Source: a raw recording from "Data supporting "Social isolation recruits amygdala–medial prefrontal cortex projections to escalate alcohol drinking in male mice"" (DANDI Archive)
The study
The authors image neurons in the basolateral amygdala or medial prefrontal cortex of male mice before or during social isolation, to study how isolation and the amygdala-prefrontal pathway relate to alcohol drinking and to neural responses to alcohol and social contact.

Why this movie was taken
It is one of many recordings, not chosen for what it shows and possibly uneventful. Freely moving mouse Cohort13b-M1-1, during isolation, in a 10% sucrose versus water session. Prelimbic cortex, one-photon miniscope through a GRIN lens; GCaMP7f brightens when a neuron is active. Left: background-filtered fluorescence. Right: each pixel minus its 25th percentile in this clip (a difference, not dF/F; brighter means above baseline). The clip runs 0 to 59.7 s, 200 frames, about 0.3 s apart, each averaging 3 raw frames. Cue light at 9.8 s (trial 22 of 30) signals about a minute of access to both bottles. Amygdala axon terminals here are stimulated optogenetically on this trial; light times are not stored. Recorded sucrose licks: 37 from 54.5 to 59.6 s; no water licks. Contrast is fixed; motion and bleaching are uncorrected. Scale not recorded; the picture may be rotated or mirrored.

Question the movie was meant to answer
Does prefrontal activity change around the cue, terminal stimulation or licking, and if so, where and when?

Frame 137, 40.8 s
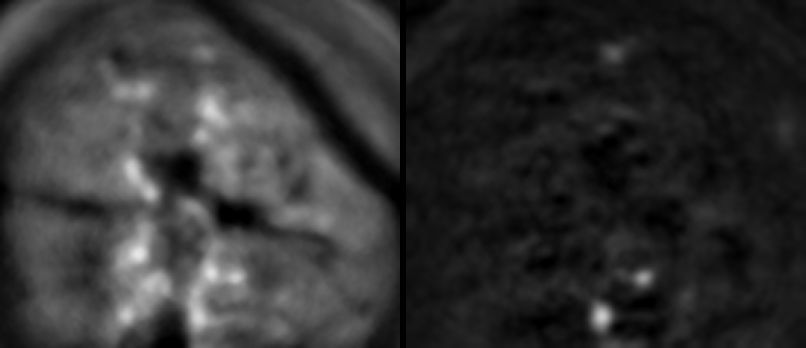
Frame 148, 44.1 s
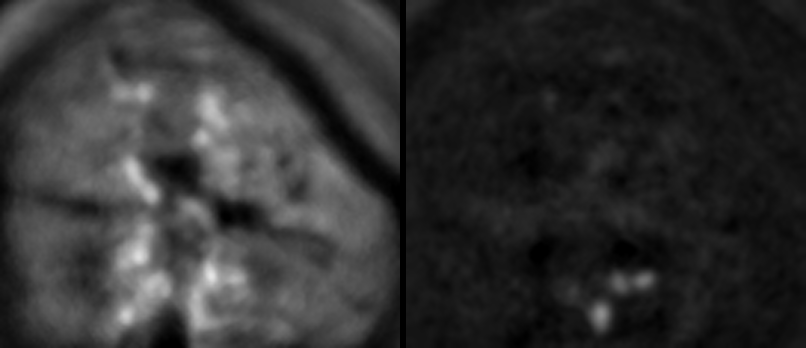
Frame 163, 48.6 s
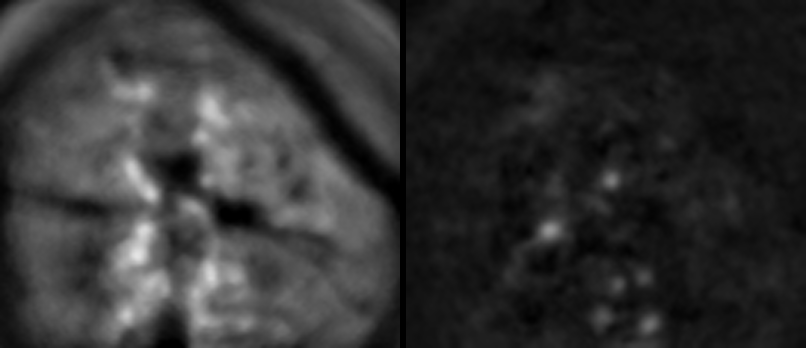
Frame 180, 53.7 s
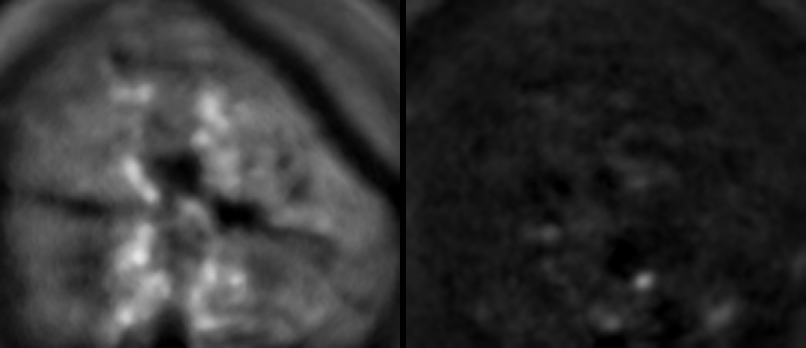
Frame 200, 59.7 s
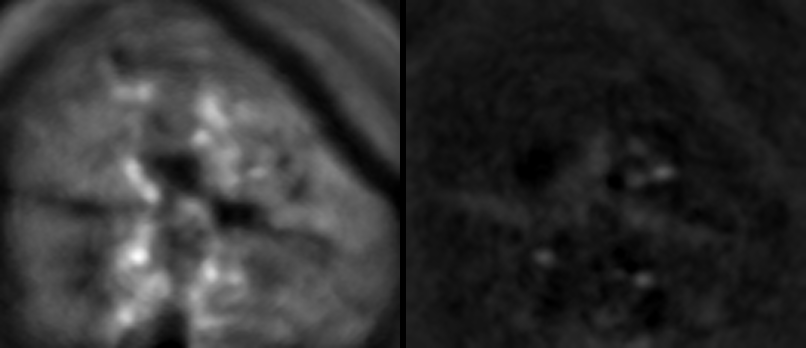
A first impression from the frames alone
A soma-sized spot at the junction neuron falls below baseline around the lick bout while its neighbours fire. The notes say this neuron stays at baseline during licking, but the close-ups suggest more. A compact dark spot is visible at its site by 54.3 s, with a slightly offset hint at 53.7 s. It persists at 56.1, 57.9 and 59.7 s and matches the place where the neuron was bright at 45.9 to 49.2 s. The outer neighbour, the soma above it and later the outer neuron are bright around it. The first lick is at 54.5 s. This neuron is one of the most often active in the clip, so a drop below its 25th percentile could mean that tonic firing pauses, for instance through local inhibition recruited with the approach or lick ensemble. The spot remains at 59.7 s when the neighbours are weak, which argues against a simple filter surround. A shift of the adjacent vessel or slight defocus could still darken the same place, since the opposite bank also dims.

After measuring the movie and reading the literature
A busy neuron simply settles to its floor
The dark spot seen during sucrose licking is real, but in this one cell and one licking bout it marks a frequently active neuron that has gone quiet again, and it looks 'below baseline' mainly because the baseline was drawn too high for so active a cell.

One prelimbic neuron beside a vessel junction fires repeatedly, then looks darker than baseline while the mouse licks sucrose and neighbours light up. Was it switched off? The decisive tests, unfiltered data and other bouts of this cell, could not be run; everything here rests on one cell and one bout.

The spot is real. It is compact from frame 180 to 200, centred within about one enlarged pixel of the cell's bright peak, about 3 raw units below the 25th percentile, and the deepest in the clip. Shifts are at most 0.1 native pixel, and the opposite bank and vessel do not darken.

A lick-driven pause is not supported. The cell last rose near 46 s and declined for 7-8 s before licking; it was already at 45-46 in the three frames around the first lick, with no step. It sat at the same level at 8.7-11.1 s without licks (43.98 against 43.92). Extrapolating the pre-lick decay gives lick residuals of +1.9 with a free but loose floor, and -0.03 to -1.15 with fixed floors, including -0.42 and -1.14 with floors from the lick-free trough. Most fixed-floor residuals are thus negative, but a lick-free placebo gives -1.9. Added drops of 2 units or more would be visible; about 1 unit would not.

The display explains the blackness. It subtracts each pixel's 25th percentile within a 60 s excerpt. This cell is above 50 units in 60% of frames, so that percentile (47) lies on the tails of its transients. Against the 5th or 10th percentile the lick level is +0.35 or -0.42. Band-pass filtering probably adds up to about 1 unit, since both long troughs coincide with a bright upper soma. Three-frame averaging cannot create a 5 s spot. In three other movies, 9 of 41 comparable spots fall in lick windows, about 12 expected, and 33 of 41 lie on top-quartile-active pixels. However, across all pixels of this clip the percentile effect is weak (r = 0.15), so I claim it for this cell only.

What is seen is silence at a previously visited low level. Its cause is untested, including any role of terminal stimulation. The decay, 3.5-5.6 s, may also contain waning firing.

The source paper counts sucrose-inhibited neurons as a class and scores against a short pre-bout baseline. This bout would not qualify on Z (-1.6), though 15-31% of arbitrary onsets in this ROI would, a caution rather than evidence against the paper. Decreased mPFC firing around lick bouts is known from electrodes (PMC3622888). The nearest paper, PMC7815594, shows dips below a tonic baseline; nothing new is left here.

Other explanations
1. Lick-recruited inhibition pausing tonic firing (original reading), about 4%. For: silent while neighbours fire; correlations after 45 s of -0.68, -0.56, -0.63 with inner, upper and outer neighbours, partly inevitable when one trace falls as others rise; mostly negative residuals. Against: decline starts 7-8 s before licking, already low before the first lick, no step, equal lick-free trough, larger placebo residual.
2. Filter surround of active neighbours, about 7% as main cause; a contribution of up to about 1 unit is likely. For: both long troughs coincide with the upper soma being bright (74 and 70); rings of the outer and left-bank cells reach -2.0 and -2.6; adding back assumed surround fractions raises the lick level to 44.3-45.5, shrinking the deficit from 3.1 to 1.9-2.8. Against: the inner soma's ring at the junction's distance is only about -0.3 to -0.7; the spot is centred on the cell; the trace touched 43.9 at 41.4 s with inner and upper somata quiet.
3. Motion or defocus, about 2%: shifts at most 0.1 px; opposite bank not darker. Defocus itself was not measured.
4. Bleaching, about 1%: equal floors 45 s apart.
5. Amygdala terminal stimulation: not separable. Methods say light runs from cue to bottle retraction, but the cell rose several times after the cue.

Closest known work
PMC7815594, Calcium Imaging and the Curse of Negativity (opened in passages), nearest: tonic firing raises the fluorescence baseline, so inhibition shows as a dip below it. Here the raised 'baseline' comes from discrete bursts and a percentile, so the dip needs no inhibition. Nothing of substance is left as new.
PMC13633117 (opened in passages): same dataset; mPFC neurons inhibited by sucrose as a class; not this cell.
PMC3622888 (opened in passages): rat mPFC units with increased or decreased firing around lick-bout onset, from spikes; the proposed biology is thus known.
PMC8815790 (opened in passages): false transients from neighbours and background; a related artefact.
PMC5871355 (CNMF-E; not opened, title and opening only): a method of the kind used.

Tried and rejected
Not runnable: unfiltered pixels, other bouts of this cell, CNMF-E on the full session, light times.
Rejected: motion, whole-bank dimming, bleaching and surround as sole cause, lick-locked step, lick enrichment of dark spots.
Against or limiting my reading: lick-period deficit barely tracks P25-P5 over all pixels (r = 0.15), so the percentile account is claimed for this cell only. The clip's other deep spot (10.2 s) is on a weakly active pixel (97th percentile only 4.6 above P25). In the main clip 1 of 2 deep spots is in the lick window against 0.2 expected, too few to test. The 15% alcohol movie had no deep spots. 8 of 41 spots in other movies are not on top-quartile pixels. Excluding lick frames, P25 is 48.3, so the display deficit would be larger, not smaller.
The paper-style Z at 54.6 s is -1.63 or -1.61, inside the 1.98 limit; 31% or 15% of arbitrary onsets give Z < -1.98 here, against 1-2% at a quiet point, in a raw ROI at 0.3 s, not the authors' traces.

